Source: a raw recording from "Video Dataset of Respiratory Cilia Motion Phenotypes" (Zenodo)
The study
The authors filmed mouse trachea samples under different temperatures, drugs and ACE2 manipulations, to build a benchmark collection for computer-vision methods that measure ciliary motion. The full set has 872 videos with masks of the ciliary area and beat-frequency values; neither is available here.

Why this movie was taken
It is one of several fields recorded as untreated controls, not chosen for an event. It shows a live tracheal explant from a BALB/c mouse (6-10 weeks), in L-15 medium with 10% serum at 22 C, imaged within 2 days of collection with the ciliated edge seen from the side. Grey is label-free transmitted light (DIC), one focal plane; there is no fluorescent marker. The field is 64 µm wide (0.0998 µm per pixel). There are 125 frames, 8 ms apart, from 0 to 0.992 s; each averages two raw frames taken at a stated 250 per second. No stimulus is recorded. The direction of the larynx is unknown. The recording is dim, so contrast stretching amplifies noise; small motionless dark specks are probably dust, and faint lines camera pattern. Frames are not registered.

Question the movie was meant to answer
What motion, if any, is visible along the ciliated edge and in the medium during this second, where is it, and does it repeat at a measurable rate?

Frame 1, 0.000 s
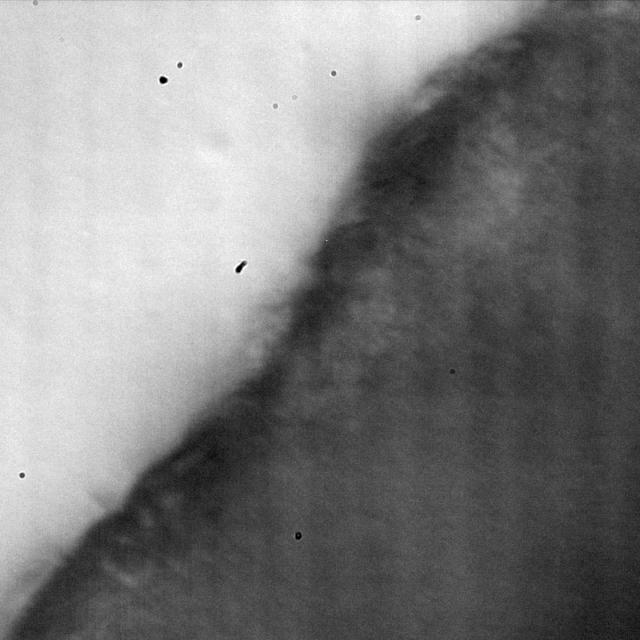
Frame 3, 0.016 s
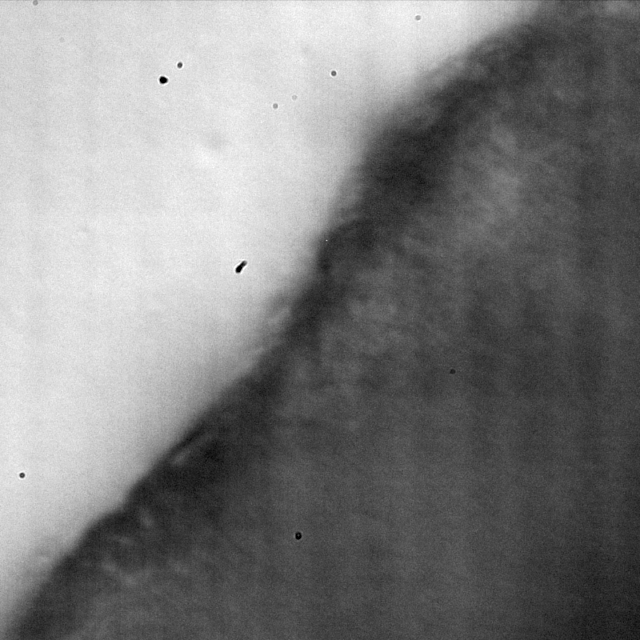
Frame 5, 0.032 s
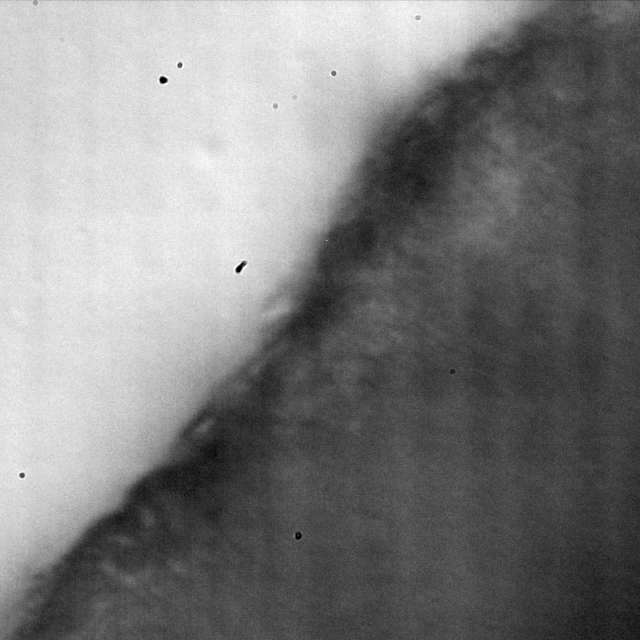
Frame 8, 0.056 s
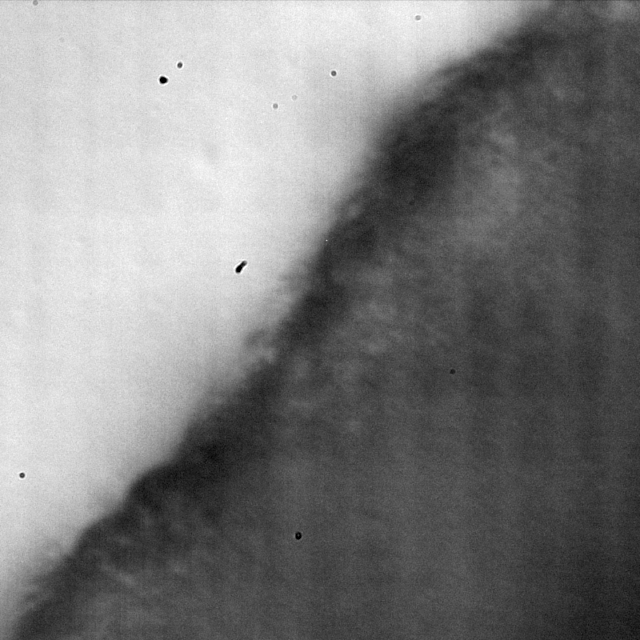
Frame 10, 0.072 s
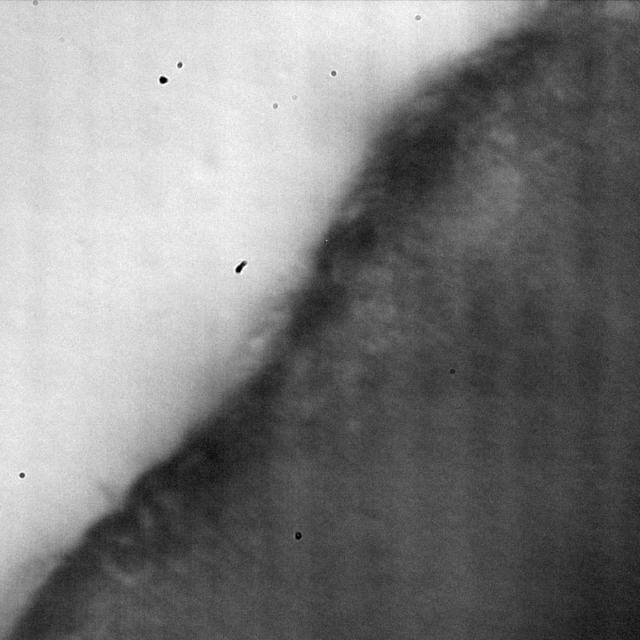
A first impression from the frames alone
Two ciliary beat-rate domains within one 64 µm stretch, with a sharp step at the rounded cell. Seen: the lower-slope streak and notch bundle return about every 72-80 ms (roughly 13 Hz) through the whole second. The shoulder streak returns about every 96-104 ms (roughly 10 Hz); the kymograph shows separate bright patches near 0.65, 0.75, 0.85 and 0.95 s. Inference: neighbouring multiciliated cells hold different intrinsic rates or loads and are too weakly coupled hydrodynamically to share one rate. Cells share temperature and medium here, so neither explains the step. A single average rate for this field would hide it.

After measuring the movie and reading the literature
Neighbouring airway cilia beat at two different speeds
In one film of mouse windpipe lining, cilia beside a bulging cell beat about 14 times a second on one side and about 9 times a second on the other, with the change seen over two to three thousandths of a millimetre.

What could not be tested comes first. One second in one focal plane, without cell-border labels, cannot show why two stretches beat differently, whether the border stays put for longer, or whether both sides are at the same depth. The claim is one step in one field.

Airway cilia move mucus by coordinated beating, and a field is often given one beat rate. This field has several. Along the ciliated edge the dominant rate climbs to 14.6 Hz, then falls to 9.1 Hz at 50 µm of arc. In the mid-band the fast share of power drops from 0.93 to 0.11 over about 2.6 µm, at the upper rim of the visible rounded cell. Beat counting agrees: 72 ms against 104-120 ms. Uniform neighbouring 10 µm stretches at least 4 Hz apart occur only there, and none of 300 correlated-noise surrogates was as strong. Shift, flicker, lumen and deep tissue do not explain it. The observation is confirmed and the step is larger than first reported.

Several results limit it. There are more than two domains: the lower slope holds an 11.6 Hz patch between faster stretches. A looser step test is passed by 22 of 40 surrogates, so the smaller steps, and the five in ctl_3, are suggestive only. Two other movies were not testable. Other steps showed no obvious rounded cell, which lowers the chance that such cells cause borders.

Could the recording have made it? Averaging frame pairs cannot create two rates (inference; Nyquist is 62.5 Hz). Smoothing (1.5 pixels, 0.15 µm) is much narrower than the step. The one-second excerpt limits resolution to about 1 Hz, well under the 5 Hz step. Projection remains the main rival: both rates appear at 49-51 µm at different distances from the edge. A continuous outline and similar texture on both sides argue against it without excluding it.

The two sides drift by about 4.7 cycles per second, so they are not locked. Differing intrinsic rates or loads with weak coupling is a reasonable inference: Volvox flagella lock at up to about 10% mismatch when close, and here it is about 45%. Shared medium and temperature make those unlikely causes.

The nearest paper is the zebrafish nose and brain study, which reports stable frequency patches and only local synchrony. One mouse trachea paper instead describes beating in unison at 9.8 ± 0.84 Hz. The record does not mention the step. What is left as new is a measured, sharp example in mouse trachea, not a new principle.

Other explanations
1. Projection: the two sides lie at different depths or folds and only look adjacent (about 20%). For: thick explant in side view, both rates present at different distances from the edge at 49-51 µm. Against: continuous outline, compact switch, similar texture. Cannot be settled without a focus series.
2. Noise or chance: very unlikely for the 50 µm step (0 of 300 surrogates as strong); not excluded for the smaller steps.
3. Smooth gradient or one shared rate: rejected at 50 µm; gradients exist within domains (13 to 14.6 Hz).
4. Harmonic or aliasing: rejected; ratio about 1.5-1.6, Nyquist 62.5 Hz, peak counting agrees.
5. Flicker, image shift, camera pattern: rejected.
6. The rounded cell causes the border (gap in cilia, or unhealthy cell): untested (about 15%). One coincidence in one field. The lower-slope steps in this movie showed no comparable isolated rounded cell on inspection, and in ctl_3 no clear one was seen at the 33 or 61 µm steps, so a rounded cell is not evidently required.

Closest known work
Nearest: PMC9940908 (opened, passages), zebrafish nose and adult brain. CBF is heterogeneous but organised in patches, stable over 10 min and in depth; a cell's rate matches its patch; coherence drops at about 20 µm. It cites Feriani 2017 (not opened) on human airway cells as agreeing. Same: Fourier frequency patches, synchrony only local. Differs: species, organ, not edge-on. Left as new: only the case, a measured sharp step in wild-type mouse trachea located at a visible cell.
PMC8008965 (opened, passages): mouse trachea; wild-type cilia mostly "beat in unison with a consistent frequency" (9.8 ± 0.84 Hz). Same tissue, different conditions; this field differs from that description.
PMC5799192 (opened, passages): human bronchial cultures, 18.3 ± 3.2 Hz; a frequency map is in its Fig. S2, which I could not see.
PMC10394421 (opened, passages): software for frequency maps and within-field distributions in cultured airway.
PMC3607980 (opened, passages): ciliaFA, regional CBF maps.
PMC4113993 (opened, passages): Volvox flagella, locking at up to 10% mismatch when close, drift when far.
PMC8827335 (opened, passages): excised tracheas, disordered wave field, area-averaged CBF.
PMC12566158 (opened, one passage): mouse trachea method; nothing on local steps there.

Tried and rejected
- Shift, flicker, lumen and tissue controls: do not produce the rates.
- Time-shuffle null: too lenient alone, since it destroys autocorrelation.
- Short-window step counting: not discriminating, 22/40 and 31/40 surrogates pass.
- Stringent 10 µm test: passes only at 50 µm, 0/300 surrogates as strong.
- Two-domains-only reading: not kept.
- Cross-correlation as proof of decoupling: dropped as weak.
- Edge trace in m1_22_7 did not follow a ciliated edge well, so its apparent steps are not counted.
- Needed but impossible here: longer clip, focus series, cell-border label, calcium or load perturbation.

